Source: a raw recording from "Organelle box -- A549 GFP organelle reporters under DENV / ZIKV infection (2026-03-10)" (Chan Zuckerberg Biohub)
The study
Live A549 human lung adenocarcinoma cells, each well carrying one GFP-tagged organelle marker (NPM1, H2BC21, ACTB, SLC3A2 or G3BP1), were imaged in 3D every 6 h on a spinning-disk confocal, with Dengue virus, with Zika virus, or uninfected (two replicate wells).

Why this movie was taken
It is one of 16 Zika fields (well D4) with the SLC3A2 marker, part of a systematic collection; it was not chosen for what it shows and may be uneventful. Dengue (C4) and uninfected (A4, B4) fields share its layout and fixed contrast. Left panel: GFP-tagged SLC3A2, a plasma membrane marker, as the archive's maximum projection, which may not span the cells' whole depth; gamma 0.7, reduced in size, brightest parts can saturate. Right panel: label-free phase of the same field, one plane, reconstructed from brightfield. 0.353 µm per pixel. Only 4 frames, at 0, 6, 12 and 18 h after the first; filming began a few hours after virus was added, dose not given. No channel shows which cells are infected. Cells can move, divide or detach unseen between frames. No correction for bleaching, drift or focus was added. Fields of one well may overlap and are not independent replicates.

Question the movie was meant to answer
In a well given Zika virus, do the distribution or brightness of the SLC3A2 marker, or cell shape and number, change over 18 h, and how does this compare with uninfected and Dengue wells?

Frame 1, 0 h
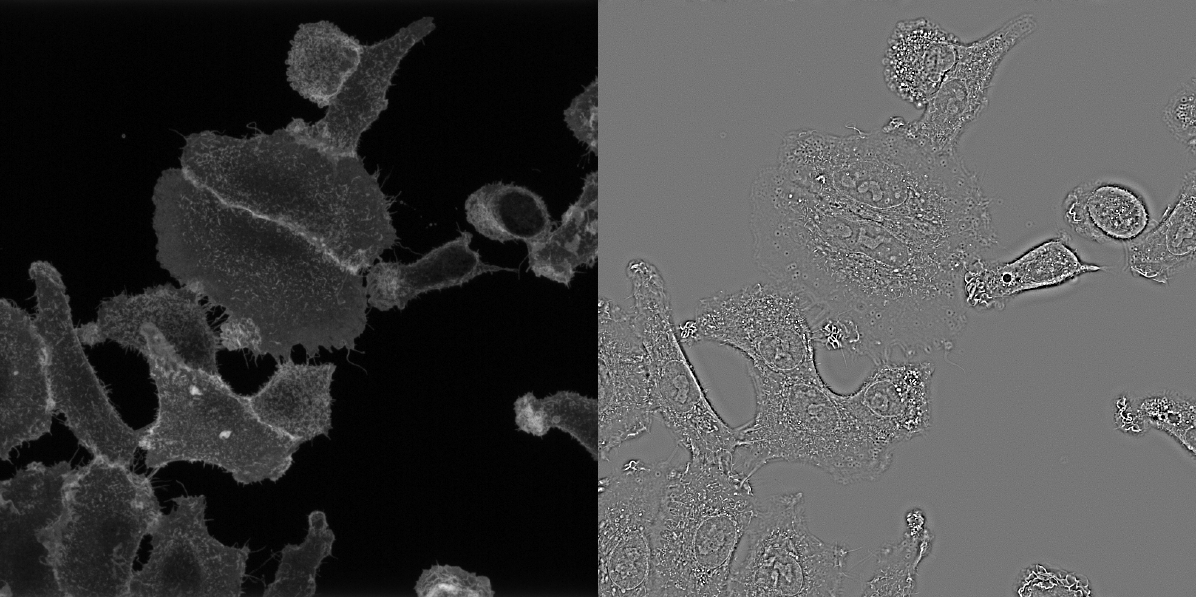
These A549 lung carcinoma cells carry GFP-tagged SLC3A2 (CD98 heavy chain), a single-pass glycoprotein. In other work it escorts amino acid transporters such as LAT1 to the surface and supports integrin signalling, so its signal reports plasma membrane and how that membrane is folded. Zika is known to enter by endocytosis and replicate on ER membranes. It could alter SLC3A2 indirectly, through changed protein synthesis or secretory traffic, or by making cells round up and detach.

At this first time point, a few hours after virus was added, most cells are well spread and attached in loose islands with open substrate between them. SLC3A2 lines the whole surface, picking out short microvillus-like ridges and fine edge protrusions, filopodia or retraction fibres. It is brightest along cell contacts, where two membranes lie together, and at ruffled, folded ends. Two compact bright patches in one cell could be membrane folds or internal stores; a projection cannot separate them. Nuclei with nucleoli are clear by phase in the flattest cells.

A few cells are compact, including one whose large oval interior excludes the marker, but sparse A549 cultures normally vary this much. Nothing here identifies an infected cell, so this frame serves as the baseline.

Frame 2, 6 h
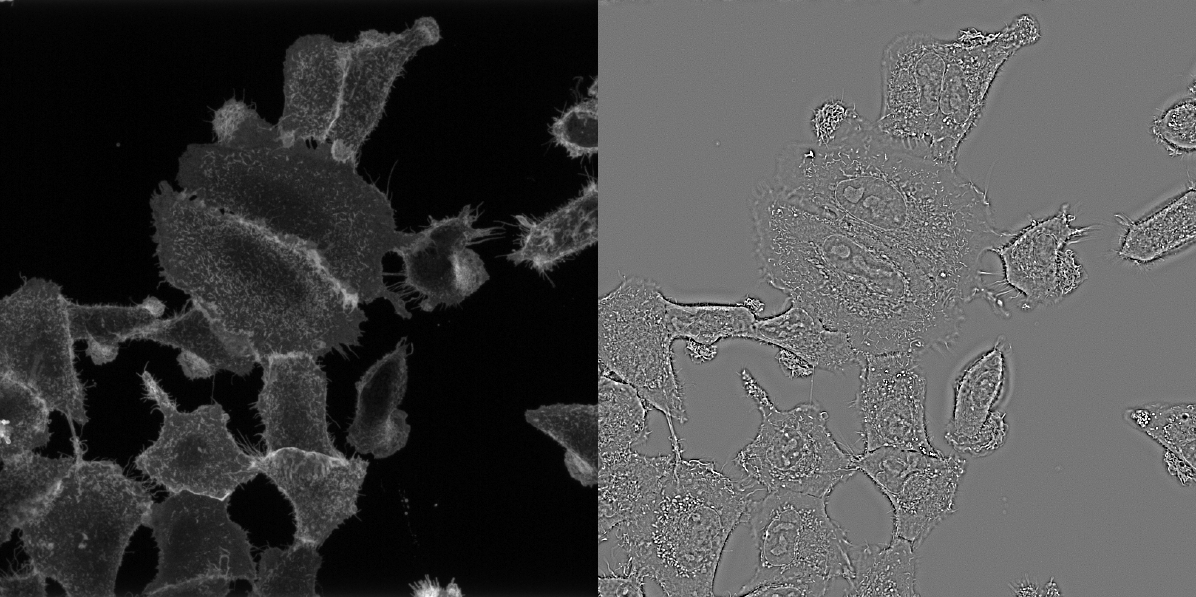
The A549 cells have mostly been crawling, spreading and exchanging neighbours, as motile carcinoma cells do in sparse culture. The compact, granular cell at the top of the island has apparently flattened against its elongated neighbour; they now share a long SLC3A2-rich border, with clear nuclei by phase. The two large flat cells stay put, but the border between them has begun to loosen at its outer left end: the bright SLC3A2 line there has broken up and small holes of about 1 µm² or less show bare substrate. Below them, the smaller cells have rearranged too much to match individually, forming sharp new contacts. Puncta on nearby bare substrate are probably membrane left by a retracting or migrating cell.

SLC3A2 remains at the surface. The lower large cell has grown denser ridges that reach much closer to its edge, while its upper neighbour keeps a broader smooth margin. The lower cell's outline has hardly changed (about 2,600 µm² at both times), so this is probably turnover of actin-based microvilli or ruffles, or a focus difference, and not refolding by retraction. The two bright patches are no longer recognisable, so they were probably transient, if their cell is still here.

I see no clear cell loss or widespread rounding, and nothing that needs Zika to explain it.

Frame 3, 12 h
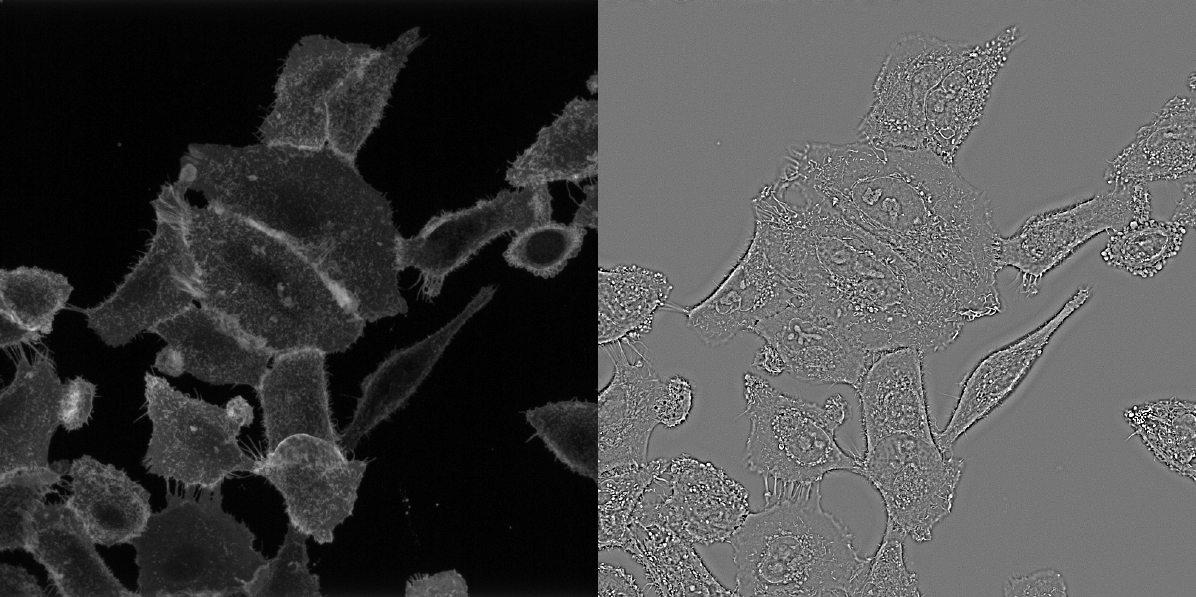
The A549 cells are still remodelling their contacts, and junctions have been pulled apart in at least two places. The polygonal cell and the dim, flat cell below it shared a continuous SLC3A2-rich border at 6 h; now only thin membrane strands bridge a gap, probably where adhesions held while the cell bodies drew back. Between the two large flat cells, the outer left end of the border has opened into a hole of about 30 µm², although the rest is still bright. A smaller cell has wedged against the lower large cell beside that hole, with folded, fibre-like membrane where they overlap. On the other side, the cell docked to the island's edge has probably extended to reach cells further right, and a free spindle below it has probably lengthened and touched the island.

On the lower large cell, long winding ridges have given way to finer, shorter ones, with a few brighter patches near the nucleus. Microvillar actin turnover or a focus shift could explain the ridges; the patches could be folds or endosomes.

Several smaller cells look more granular by phase, perhaps from vesicles, lipid droplets or thickening, and a compact oval cell on the right has a beaded, blebbing edge. The compact cell at the top had a similar edge at 0 h and apparently flattened by 6 h, so this need not mean death. Without an infection marker none of it can be assigned to Zika, and widespread rounding is still absent.

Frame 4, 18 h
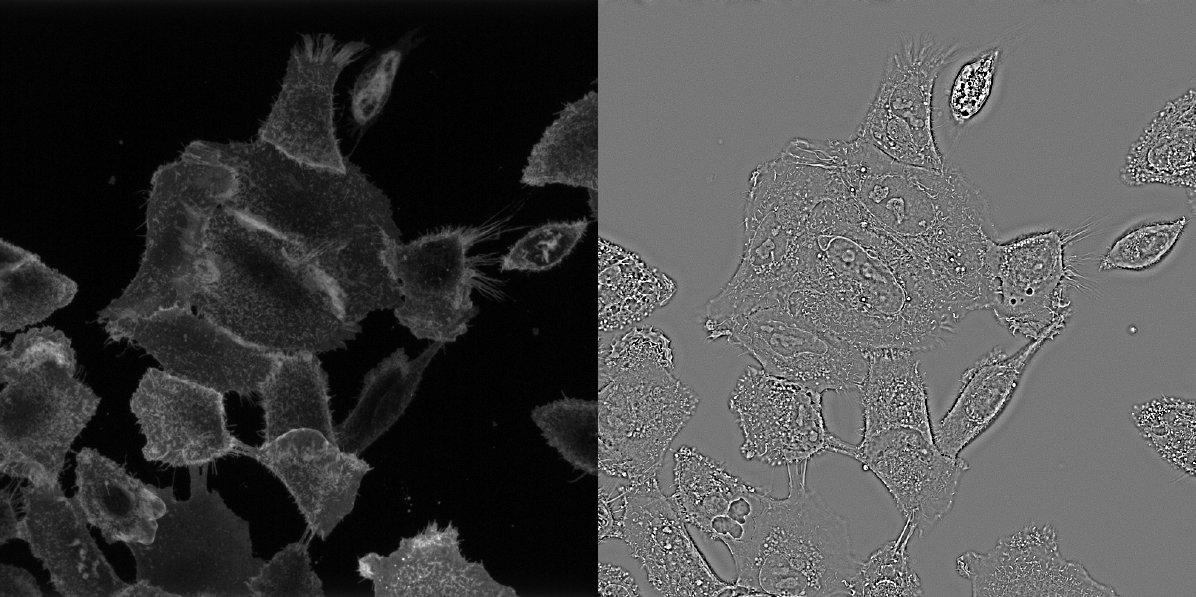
The A549 cells are breaking some contacts while tightening others. The top pair has separated: one cell stays docked to the island and trails a fan of retraction fibres, while its elongated partner is probably the small, dense spindle beside it, with about half the spread area (roughly 660 to 310 µm²) and the strongest phase contrast in the field. The cell on the island's right edge has also shortened, leaving long SLC3A2-lined fibres toward a neighbour it apparently lost. Between the polygonal and dim flat cells, many strands have become a few thicker tethers. On the left, the cell wedged there at 12 h has probably spread broadly over the hole that had opened between the two large cells, leaving only a small opening.

The bright perinuclear patches on the lower large cell have gone, so they too were transient. At lower left, one cell has acquired two rounded compartments by phase, about 7 and 11 µm across. Smooth SLC3A2-lined lobes lie over and beyond them, but SLC3A2 is not enriched along their borders. The lobes look like blebs or overlapping lamellae; the compartments could be vacuoles or fluid trapped under the membrane. Zika-induced ER-derived vacuoles, known from other work (PMC6971992), remain possible.

The dense top spindle is the best candidate for a stressed or dying cell. The second compact spindle, on the right, is near where a compact oval cell sat at 12 h, so its shape may not be new. Most cells stay spread with surface SLC3A2, so this field shows no clear Zika effect.

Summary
SLC3A2 is the heavy chain that, in other work, carries amino acid transporters to the plasma membrane and supports integrin signalling (PMC9418156). Here the tagged protein shows A549 cells continually reshaping their surface. At 0 h, most cells were spread in loose islands, with SLC3A2 over short ridges and fine protrusions and brightest where membranes met or folded. By 6 h, a compact cell had apparently flattened against its neighbour, smaller cells had formed new contacts, and small holes had appeared at one end of the border between two large flat cells. By 12 h, that end had opened to about 30 µm², another junction had been drawn into membrane strands, and a smaller cell had wedged in beside the hole. By 18 h, that cell had probably spread over the hole, the strands had become a few tethers, and the top pair had separated, one cell trailing retraction fibres and the other probably shrinking to a dense spindle. One cell also had large rounded compartments. Migration, adhesion and retraction could explain most of this.

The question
This movie answers only partly. Across all four frames SLC3A2 stays mainly at the surface. Mean signal per cell-covered area fell by about 5 to 8%, small enough for thinning, focus or bleaching to explain. Cells change shape greatly but most remain spread, and I see no fall in number, though cells crossing the field edge prevent a firm count.

Set beside three uninfected fields from two wells, the clearest difference is slower filling of the substrate: covered area rose from 42 to 46% here, against 34 to 60%, 51 to 77% and 46 to 63%. Rounded cells that looked mitotic appeared in two uninfected fields, one replaced by two cells 6 h later; none was seen here. However, another Zika field from the same well rose from 60 to 77% and a Dengue field from 60 to 81%, so slow filling may be local. SLC3A2 signal rose by about 3 to 18% in the three uninfected fields and fell by about 6% in the other Zika field and 15% in the Dengue field. That is a lead only: there is one well per virus, crowding differs, and infected cells are unmarked. Compact cells, retraction fibres and bright patches also occur uninfected. In A549 cells the timing of Zika damage depends strongly on dose, shifting by about 19 h per tenfold dilution (PMC9431523), and the dose here is not given, so 18 h may be too early.

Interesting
1. At 18 h, one lower-left cell has two rounded compartments by phase, about 7 and 11 µm across, with SLC3A2-lined lobes over and beyond them but no SLC3A2 enrichment at their borders. They could be vacuoles, including Zika-induced ER vacuoles (PMC6971992), or fluid trapped beneath blebs or lamellae. Confidence is high for the structures, low for cause. Test with the original z-stacks, an ER marker, fluid-phase dextran and viral envelope or NS protein staining.

2. The compact spindle right of the island at 18 h has bright SLC3A2 patches over its interior, whereas a compact cell near the same place had a dark centre at 12 h. This could be internalised marker, or folded upper membrane that came within the projected depth as the cell flattened; uninfected cells also show bright interior patches. Confidence is low, from one cell. Test with optical sections, surface antibody without permeabilisation, and endosome and death markers.

3. The two large flat cells keep most of their shared SLC3A2-rich border for 18 h, yet one end opens and is then probably covered by a third cell. The surviving part may be an overlapping or folded junction. Confidence is high for the opening, moderate for the covering, low for mechanism. Test with E-cadherin and actin imaging every few minutes, in uninfected wells too.

